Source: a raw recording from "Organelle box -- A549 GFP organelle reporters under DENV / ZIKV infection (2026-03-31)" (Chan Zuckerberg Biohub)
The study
Live A549 human lung adenocarcinoma cells, each well carrying one GFP-tagged organelle marker, were imaged in 3D on a spinning-disk confocal in two uninfected wells, a dengue-infected well and a Zika-infected well. The collection allows organelles and cell shape to be compared across these conditions.

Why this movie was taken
It is one of 9 dengue fields (well C6) with this marker; there are also 9 Zika fields (D6) and 17 uninfected fields (A6, B6). Nobody chose it for what it shows. Left: GFP-RAB11A, marking recycling endosomes, as a maximum projection that may not span the full cell depth (gamma 0.7; brightest parts can saturate). Right: label-free phase, one plane, reconstructed from brightfield. There are only 4 frames, at 0, 6, 12 and 18 h after the first; filming began a few hours after virus was added, dose not given. Scale is 0.352 µm per pixel. No channel reports which cells are infected. Cells can move, divide or detach unseen between frames. Bleaching, drift and focus are uncorrected; contrast is fixed across the set. Fields of one well may overlap and are not independent replicates.

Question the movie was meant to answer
Does the RAB11A signal, or the shape and number of cells, change over 18 h in a dengue-exposed well, and does any change differ from uninfected wells?

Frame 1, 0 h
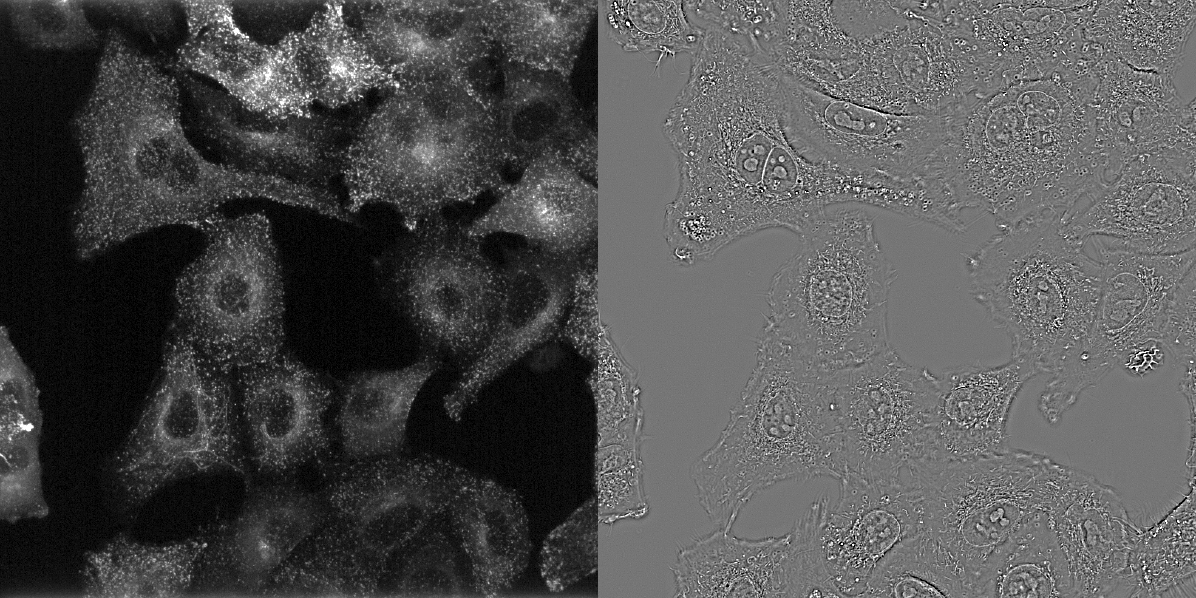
These A549 lung epithelial cells sort internalised receptors and membrane through recycling endosomes, where RAB11A, when GTP-bound, recruits motors and tethers that carry vesicles back to the plasma membrane. In many cell types this compartment gathers near the centrosome and sends carriers outward along microtubules. Dengue virus, from other work, enters by endocytosis, fuses from acidified endosomes and replicates on ER membranes, so recycling could be altered through entry, membrane rearrangement, egress or general stress. The experiment asks whether the compartment or the cells change over 18 h.

At this first time point, a few hours after exposure, the cells look mostly well spread and attached, forming a patchy sheet with open gaps. RAB11A marks fine puncta throughout the cytoplasm and out to the cell margins, over a hazier signal that probably combines cytosolic GFP-RAB11A with unresolved vesicles. Several cells also concentrate it beside or around the nucleus, as expected of a pericentrosomal pool. Brightness differs greatly between neighbours, probably reflecting expression as well as cell thickness. The large cell in the close-up appears binucleate, its paired nuclei pressed together, which could follow failed or unfinished cytokinesis. Nothing here identifies infected cells, so this frame serves as an early reference, not a pre-infection baseline.

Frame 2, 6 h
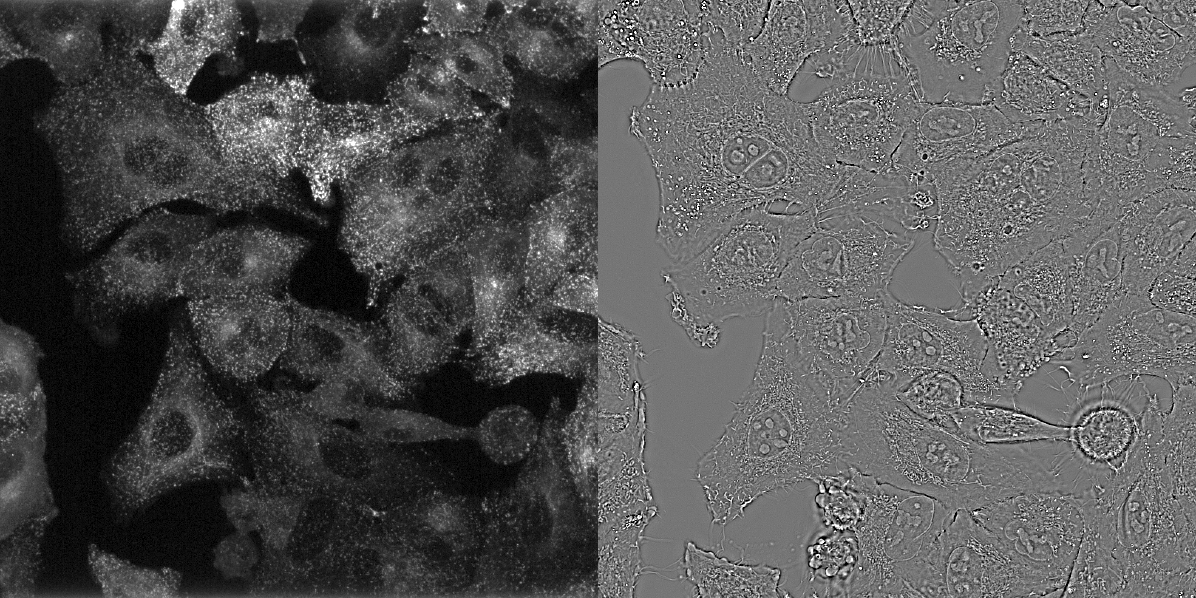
The cells are migrating, spreading and probably dividing, so they now cover about 90% of the field instead of about 77%, and neighbours almost meet around a small remaining central gap. Cells entering the field could add to the crowding, which six-hour sampling cannot separate. Two adjacent bright cells, probably the bright pair seen earlier, lie about 20 µm nearer the gap, and a blunt process packed with RAB11A puncta points into it. Recycling carriers may be returning membrane and integrins there, although a thick process would also look bright in projection.

Most cells keep scattered puncta, many with a juxtanuclear pool, so recycling endosomes show no clear common reorganisation. The two large multinucleate cells persist, which makes a brief late-mitotic stage unlikely; the second also shows a third, smaller nuclear profile.

One cell has rounded up while apparently tethered to an elongated neighbour; mitotic rounding and detachment both fit. At the lower edge of the sheet two similar-sized, lobed bodies lie side by side, covered in blebs and still carrying GFP-RAB11A as smooth signal. Cells bleb in cytokinesis and while respreading as well as in apoptosis [PMC6391022], so they could be daughters finishing division or a dying pair. Neither reading points to dengue.

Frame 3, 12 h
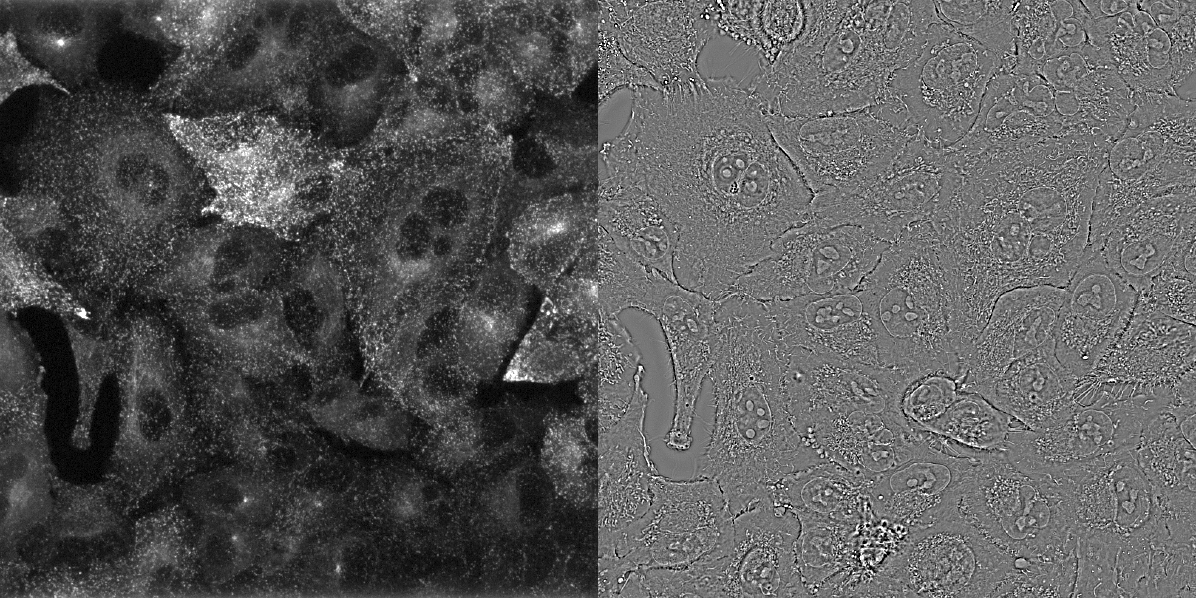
The cells have nearly sealed the sheet and now cover about 99% of the field: spreading neighbours have closed the central gap, and cells have filled most of the large open area beside it, leaving a narrow channel with one slender process in it. Migration, spreading and division probably all contribute, with arrivals possible.

The brightest cell no longer has its blunt process and is now wedged among neighbours, as expected if contact suppresses protrusion. Its RAB11A puncta remain dense throughout. Another bright cell concentrates RAB11A at a pointed tip beside the channel, perhaps recycling membrane there or retracting. Most cells keep scattered puncta, some with a compact juxtanuclear focus, so no shared reorganisation appears.

Where the two blebbed bodies lay, two small flat cells now sit side by side with intact nuclei, each with a sharp RAB11A focus on its inner side, about 14 µm apart. That favours a division over the loss of both cells; in HeLa cells, Rab11 endosomes gather at the centrosomes of daughters before abscission [PMC8933627]. A dark granular clump beside them could still be a dead cell.

Both large multinucleate cells persist, one with the same third small nucleus. Two compact cells with hazy RAB11A occupy the places of the elongated cell and its neighbour, so they probably are those cells. The rounded cell is gone, and a flat cell lies at its site; respreading, division or detachment remain possible.

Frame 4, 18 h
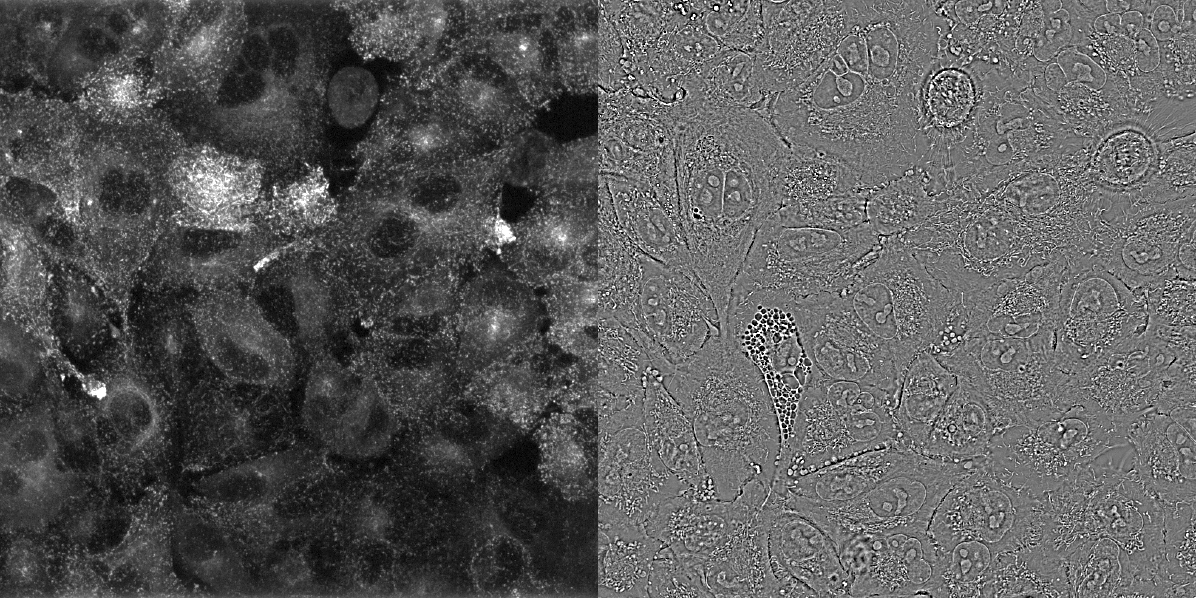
The sheet has now closed: cells have filled the remaining channel, and the large upper binucleate cell has narrowed and tapered between its neighbours. About 60 nuclei are visible, against fewer than 30 to 30 at the start, so division probably contributes to the crowding. Two cells have rounded up with fine fibres still anchoring them; neither shows a clear nuclear void, and both carry fewer RAB11A puncta over a smoother signal than spread neighbours, as in mitosis, although early detachment is possible. Two bright cells lie side by side near the upper middle. Adjacent bright cells were already there at 0 and 6 h, so these need not be new daughters.

A broad, dim cell near the top holds three large nuclei and a smaller one pressed together, which suggests failed cytokinesis, fusion or a strongly lobed nucleus. RAB11A remains concentrated at several process tips. The tip beside the old channel lies about 28 µm farther along it, favouring extension over retraction if it is the same process. Most cells retain scattered puncta or a juxtanuclear focus.

One tapered cell is packed with vacuoles, mostly about 2 µm across. They look dark where dense nucleoli look bright, so fluid-filled vacuoles seem likelier than lipid droplets. RAB11A does not obviously ring them, so swollen recycling endosomes are less likely; stress or infection remains a guess. Overall, this field shows no shared RAB11A reorganisation or widespread loss.

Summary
RAB11A directs recycling endosomes that return internalised membrane and receptors to the cell surface, typically from a pool near the centrosome. At 0 h, a few hours after dengue was added, the cells formed a patchy sheet over about 77% of the field and carried RAB11A in scattered puncta, some with a juxtanuclear focus. By 6 h they had spread and migrated into the central gap, and a RAB11A-rich process pointed into it. One cell had rounded up, and two blebbed bodies lay side by side. By 12 h the central gap had closed, a narrow channel remained, and two small cells with facing RAB11A foci sat where the blebbed pair had been, so that pair probably was dividing rather than dying. By 18 h cells had filled the channel and packed more tightly, and two had rounded as if for mitosis. Visible nuclei roughly doubled, probably by division plus arrivals, although no cleavage was caught. RAB11A stayed punctate in most cells, with strong accumulations at a few process tips at 12 and 18 h. Clear losses stayed sporadic, so most cells kept their adhesion and shape control.

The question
Yes for crowding and shape over time; no for a visible RAB11A change or a dengue effect. Cell number rises and shapes shift from free-edged to confluent. Three uninfected fields do the same: coverage rises from about 66–78% to 98–99% there, and from about 74–80% to 96–100% in this and two other dengue fields. RAB11A shows no consistent change: puncta per cell area rise slightly in all six fields and their contrast falls slightly in all six, as expected if cells thicken. Bright tips, smooth rounded cells and multinucleate cells also appear in the uninfected fields. With no infection marker, few cells and fields that are not independent, a small effect, or one confined to infected cells, could be missed; ordinary growth can explain what is seen.

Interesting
1. One tapered cell at 18 h is packed with vacuoles that RAB11A does not obviously ring. Their dark look favours fluid over lipid. Another dengue field has a similarly packed cell at 18 h; an uninfected field has a cell with fewer such vacuoles. Vacuolation has been reported in dengue infection [PMC5342458], but two cells prove nothing. The appearance is clear, the cause unknown. LAMP1, neutral lipid and dengue NS3 or E staining, with counts across all fields, would separate the options.

2. RAB11A collects at process tips at 12 and 18 h, and one tip appears to advance about 28 µm along the old gap. Recycling may deliver membrane or integrins there, or vesicles may pile up in a thick or retracting tip. Uninfected cells do this too, so it needs no virus. Confidence is moderate for the accumulation, low for its role. Minute-scale imaging with a membrane marker and RAB11A knockdown would test it.

3. Large multinucleate cells persist: a cell with paired nuclei is present in all four frames, another has a third small nucleus by 6 h, and a cell at 18 h shows three large nuclei and a smaller one. Failed cytokinesis is plausible, since losing Rab11 raises multinucleation in HeLa cells [PMC12395799], as is fusion; A549 cultures may simply contain such cells. Confidence in multinucleation is high, in cause low. Frequent imaging, and counts in uninfected and marker-free cells, would test it.

